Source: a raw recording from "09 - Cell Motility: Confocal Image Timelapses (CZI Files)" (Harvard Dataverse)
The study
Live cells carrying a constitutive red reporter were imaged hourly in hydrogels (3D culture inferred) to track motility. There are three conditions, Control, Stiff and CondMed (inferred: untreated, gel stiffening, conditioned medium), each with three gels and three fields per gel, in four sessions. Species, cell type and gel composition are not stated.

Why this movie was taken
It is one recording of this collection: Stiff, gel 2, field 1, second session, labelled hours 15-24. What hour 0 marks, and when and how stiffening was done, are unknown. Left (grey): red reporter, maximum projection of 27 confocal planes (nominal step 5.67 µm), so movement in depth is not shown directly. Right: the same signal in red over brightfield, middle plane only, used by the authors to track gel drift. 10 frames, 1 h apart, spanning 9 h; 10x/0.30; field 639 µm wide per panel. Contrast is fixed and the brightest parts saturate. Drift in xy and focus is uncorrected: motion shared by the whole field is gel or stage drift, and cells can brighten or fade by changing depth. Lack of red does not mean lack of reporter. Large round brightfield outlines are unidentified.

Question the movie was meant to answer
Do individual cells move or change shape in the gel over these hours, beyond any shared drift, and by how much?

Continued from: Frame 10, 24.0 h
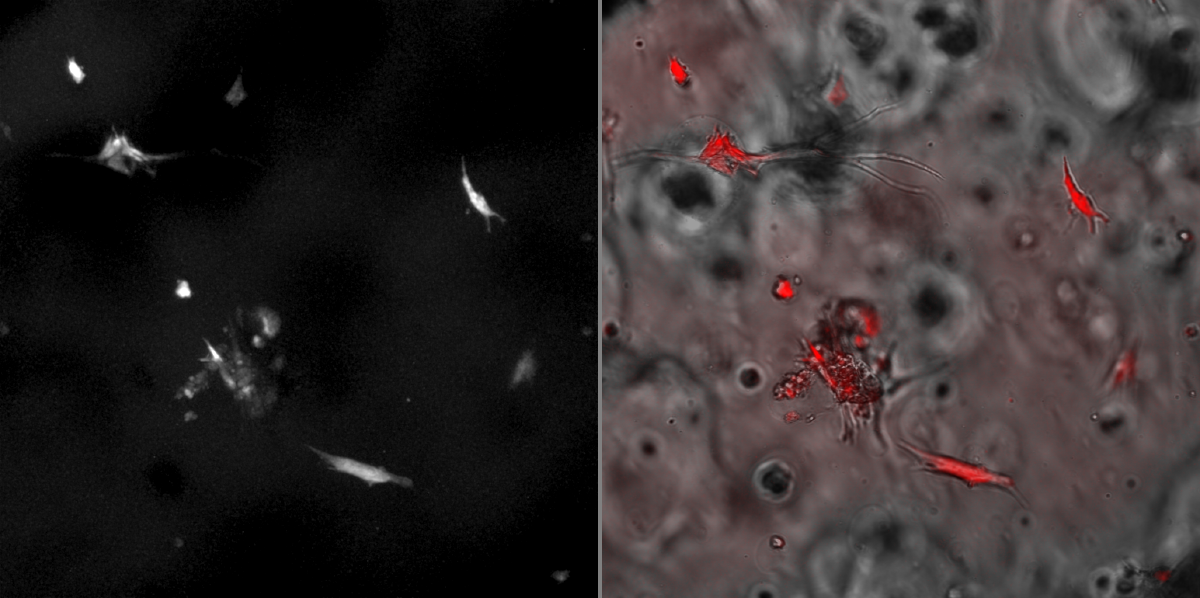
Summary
The spread reporter cells hold elongated shapes in the gel without travelling, presumably because protrusion and contraction are balanced by adhesion or confinement; forces were not measured. From 15 to 24 h, the main outline of the spindle stays about 110-120 µm long and the forked cell about 70-85 µm, depending on how faint an edge is counted.

Cells in and around the central cluster change most. One round cell loses nearly all its reporter by 17 h, and a second empties between 17 and 20 h. From 16 to 17 h, the branched cell's body and tail lose about half their reporter, and its joined pointed body follows more slowly; all are almost empty by 20-21 h and do not recover. Their outlines, including the pointed tip, stay visible in brightfield. Leakage through damaged membranes is likely but unproven.

Other activity carries little or no visible reporter. A dark body leaves the spindle's far end between 15 and 19 h. A process at the cluster's upper edge appears at 20 h, reaches about 35 µm at 23 h and withdraws by 24 h. A thin process about 30 µm long appears at the spindle's far end at 23 h.

The shared dimming to 20 h, and the brightening and haze from 21 h, also occur in the two control, two other stiff and one conditioned-medium fields examined, so they come from the imaging or from something common to the session.

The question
The movie answers this partly. Raw displacement from 15 to 24 h ranges from about 20 µm for the small cell nearest the upper edge to about 32 µm for the spindle, but the gel explains nearly all of it. Relative to the local gel, the five intact reporter cells followed end within about 3 µm of where they began, which is within the uncertainty of tracking cells that change shape slightly. In two control fields most cells moved less than about 6 µm by the same measure, so slow movement is not special to stiff gels here.

One body probably does migrate. The unlabelled dark body beside the spindle stretches at 16 h, then lies about 70 µm from its starting place by 17 h and advances a further 14-16 µm an hour to 19 h. It is out of focus, so its identity is inferred. Shape change in reporter cells is slight; compare 22 and 23 h for the spindle's process and 15, 17 and 20 h for reporter loss in the cluster. Movement in depth is unresolved, and too few fields were compared to judge an effect of stiffening.

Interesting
First, the gel stretches. Features here spread apart by about 4 per cent along one direction, nearly all by 21 h, so lower features shift about 34 µm against 18 µm for upper ones. One field from each of the other two stiff gels also expands, by about 2-3 per cent, while two control fields and one conditioned-medium field change by less than 1 per cent. Swelling or relaxation after stiffening could explain this. I am fairly confident of the stretch and unsure of the cause; embedded beads in stiff gels without cells would test it.

Second, several cells empty of reporter over similar hours. Most spread cells in one other stiff field also lost reporter, but those in a third did not, and none of the larger spread cells in the two control fields did. This hints at damage varying between stiff gels, with low confidence because so few fields were compared. A viability dye and a caspase reporter, imaged from the time of stiffening, would separate membrane rupture from slow protein loss.

Third, reporter misses much of the motility. The migrating body and the two processes carry no clear reporter, and the upper cell's arms extend far beyond its bright body, so reporter-based tracking may underestimate both movement and reach. A membrane dye, or brightfield at several depths, would test how many cells are being missed.

